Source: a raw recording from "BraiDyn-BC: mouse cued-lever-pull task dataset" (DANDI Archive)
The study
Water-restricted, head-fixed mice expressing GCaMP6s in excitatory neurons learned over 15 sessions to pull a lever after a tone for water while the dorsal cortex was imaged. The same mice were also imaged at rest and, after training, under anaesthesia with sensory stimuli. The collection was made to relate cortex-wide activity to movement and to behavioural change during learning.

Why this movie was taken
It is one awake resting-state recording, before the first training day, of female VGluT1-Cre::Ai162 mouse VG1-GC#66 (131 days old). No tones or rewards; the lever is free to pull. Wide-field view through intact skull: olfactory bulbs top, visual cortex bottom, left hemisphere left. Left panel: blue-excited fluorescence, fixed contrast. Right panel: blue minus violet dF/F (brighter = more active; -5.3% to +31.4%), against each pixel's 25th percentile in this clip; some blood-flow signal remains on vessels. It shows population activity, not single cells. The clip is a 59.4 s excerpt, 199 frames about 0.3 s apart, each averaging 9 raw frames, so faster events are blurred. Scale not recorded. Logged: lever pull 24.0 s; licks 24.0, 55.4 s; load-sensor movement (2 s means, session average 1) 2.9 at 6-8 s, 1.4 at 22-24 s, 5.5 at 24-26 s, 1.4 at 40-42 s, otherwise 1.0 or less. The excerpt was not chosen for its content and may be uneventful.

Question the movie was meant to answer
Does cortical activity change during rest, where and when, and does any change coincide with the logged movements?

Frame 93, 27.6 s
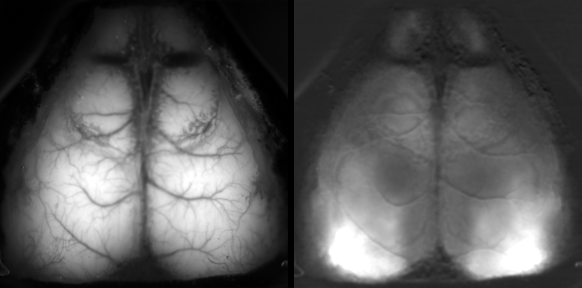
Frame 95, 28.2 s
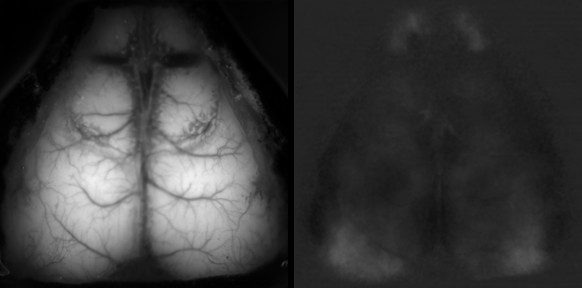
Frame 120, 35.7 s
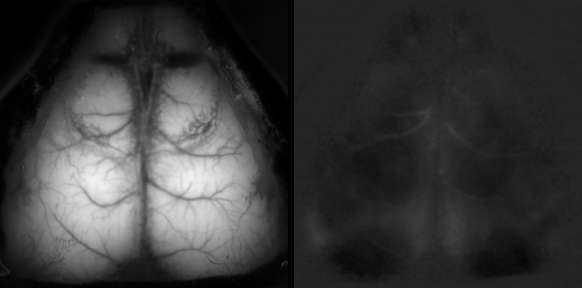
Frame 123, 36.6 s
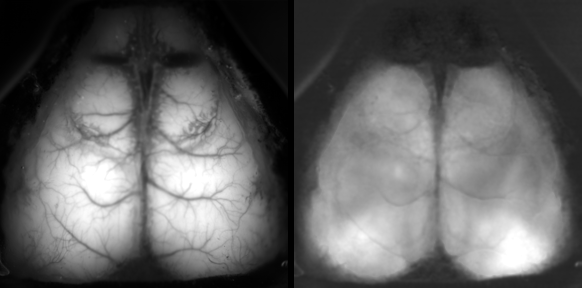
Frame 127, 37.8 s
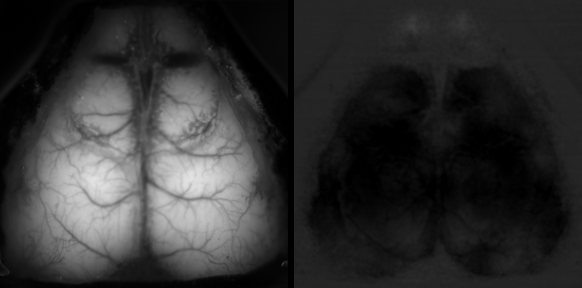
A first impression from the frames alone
Abrupt cortex-wide bursts without logged movement, two followed by cortex-wide silence. Seen: at 27.6, 36.6 and 48.0 s most of dorsal cortex activates within about one 0.3 s frame while logged movement is not elevated. The 36.6 s burst (about 17% average by the notes) exceeds the activation at the lever pull (12%). After the second and third bursts nearly all dorsal cortex drops below baseline (37.8 and 49.2 s), while the olfactory bulbs and the posterior midline stay near their own baseline, so the loss is confined to cortex. The notes find a falling violet reference around 37.8 s but almost no change at 49.2 s, so blood volume may explain part of the first trough but less of the second. Inference: a shared thalamic or arousal drive followed by synchronous withdrawal of excitation, as in low-vigilance up/down alternation, is one option. Another is large brief activity caused by the sensor line, known in some GCaMP6 crosses (PMC5604087) but not shown for this one. The three differing spatial patterns argue weakly against one stereotyped discharge.

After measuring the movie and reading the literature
Brief whole-cortex flashes in awake GCaMP6s mice
In four awake clips from three mice, large areas of the cortex lit up together for under a second 17 times, usually with no raised body-movement reading and often followed by a short dip, but the cause is untested.

What could not be tested comes first. Without EEG or LFP, pupil and face video, or the unaveraged frames, the cause of these events is not established.

The bursts themselves are real. In this resting mouse the cortical mean jumps to 13.1, 18.1 and 15.9% at 27.6, 36.6 and 48.0 s, and to 14.0% at 52.2 s. Nearly all cortex takes part, and widths are 0.5-0.9 s. Bulb, background and violet reference do not jump, so lamp flicker is excluded. None of the four has a logged pull, lick or raised load.

With the same criterion the four awake clips, from three mice, hold 17 brief large events and the two anaesthetised clips none. Of the 17, 12 cover more than 85% of cortex. Load is at or below average in 16, but three GC122 events fall in lick periods and one task event follows a tone, so only 12 are free of every logged event. The first reader's claim holds for the main clip and is narrower elsewhere. Rest is not required.

The troughs are real but modest: -3.8% at 38.1 s and -4.2% at 49.2 s. The first mostly disappears with a stronger blood correction; the second does not. Similar dips occur at 20.7, 39.3 and 51.6 s. Pooled over the 17 events a following lull beats chance (p=0.0002; 0.005 with doubled violet weight), but with doubled weight no single clip reaches 0.05. 'Silence' is too strong: zero is only this excerpt's 25th percentile, and display black is -5.3%.

Hidden movement remains possible. The image shifts at bursts, but mostly in step with which end of cortex is brighter (r -0.60 to -0.86). Since the authors registered on blue frames, activity probably pulled the registration; that is an inference, and a remainder is unexplained.

I favour ordinary bursty awake cortical activity with a brief lull (about 50%), akin to up/down alternation in quiet wakefulness (PMC5444901). Events during task and licking count against a low-vigilance version. Small movement or sensory drive is next (25%), then sensor-line discharges (20%). The nearest paper, PMC5604087, matches in size, brevity and bilaterality; the variable maps, strong visual involvement, irregular timing and lack of a clean cluster do not match. A related Ai162 cross was reported free of such activity (PMC9722264).

The source passages I read do not describe these events. What is left as new is a count in three mice of a cross not in that survey: a new case of a known kind.

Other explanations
1) Aberrant, interictal-like events from the sensor cross (about 20%). For: >10% dF/F, brief, bilateral, load not raised in 16 of 17, a following dip, two outlying peaks; Slc17a7-Cre;Camk2a-tTA;Ai93 had such events in 1/5 mice (PMC5604087). Against: no clearly separate cluster, irregular spacing (9.0, 11.4, 4.2 s), varied maps often strongest posteriorly, whereas the published events favour anterolateral cortex and are typically absent from visual cortex; Emx1-Cre x Ai162 mice reported without epileptiform activity (PMC9722264). The deciding width (<200 ms) cannot be measured here.
2) Small movement or sensory drive (about 25%, raised after rechecking the logs). For: all 3 GC122 bursts fall in lick periods, one task burst follows a tone by 0.2 s; cortical activity follows load in 2 s bins (r 0.74-0.81 at rest), and such means dilute a brief twitch. Against: load rank at bursts 0.48, chance 0.50, p=0.62; 12 of 17 have no logged event. Image shift first seemed to support movement (rank 0.79 against 0.49), but it is nearly all front-to-back and follows the posterior-minus-frontal brightness difference (r -0.60 to -0.86 in 4 awake clips, -0.50 and -0.57 anaesthetised). A remainder (rank 0.67) is unexplained. Face and eye video is needed.
3) Lamp, room light, splice or registration making the burst (<3%): against it are the bulb, background, violet and frame checks; an injected burst pattern gave <0.03 px false shift in my estimator.
4) Trough purely haemodynamic: plausible at 37.8 s, disfavoured at 49.2 s; pooled lull survives at p=0.005 but no single clip does with weight 2. A full spectroscopic correction cannot be run.

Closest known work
Nearest: PMC5604087 (opened): large, brief, bilateral widefield events in some GCaMP6 crosses without obvious behaviour. Same: size, bilaterality, little logged movement. Differs: distinct prominence-width cluster, stereotyped, anterolateral; Slc17a7 x Ai162 is not in its Table 2. Left as new here: only the count of brief bursts with a following dip in three Slc17a7 x Ai162 mice, and their absence in two anaesthetised clips.
PMC9722264 (opened): bursts alternating with silent periods, cortex-wide, including Emx1 x Ai162 mice; says similar activity can occur in awake rest. Differs: its burst state is under isoflurane.
PMC5444901 (opened): up/down alternation in quiet awake mice, intracellular. Differs: no cortex-wide calcium maps.
PMC5648115 (opened): awake and anaesthetised GCaMP6 connectivity. Differs: averages, not single events.
PMC11603655 (opened): resting widefield activity after H3 drugs, jGCaMP8m; no burst-then-dip in the passages read.
PMC6063730 (opened): slow membrane fluctuations in quiet wakefulness, single cells.

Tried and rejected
Lamp flash, frame repetition. Image shift as proof of movement: significant at first, then mostly explained by registration following brightness, leaving a remainder. Posterior lead as a rule. Stereotyped discharge. Low vigilance: unsupported, given task and licking events. 'Without logged movement' for all awake events: narrowed to 12 of 17 after comparing with the logs. 'Cortex-wide' for all 17: narrowed to 12 of 17 covering more than 85%. Trough p values from random starts were replaced by circular-shift ones, which are weaker by clip. Regression slopes for blood correction were unstable (-0.17 to 1.40), so fixed weights were used. The posterior-midline argument was not used, because dim and vessel pixels are damped or contaminated. Ten searches found no exact match for this cross, but cover only open-access titles and abstracts.
Projection, averaging, excerpting: averaging 9 frames cannot create a 13-18% rise but blurs width and regional order and can lower peaks. The per-pixel 25th percentile sets where zero lies, so 'below baseline' is relative to this 59.4 s excerpt. Display black is -5.3%, which exaggerates the look of silence. One excerpt per session gives no session-wide rate.

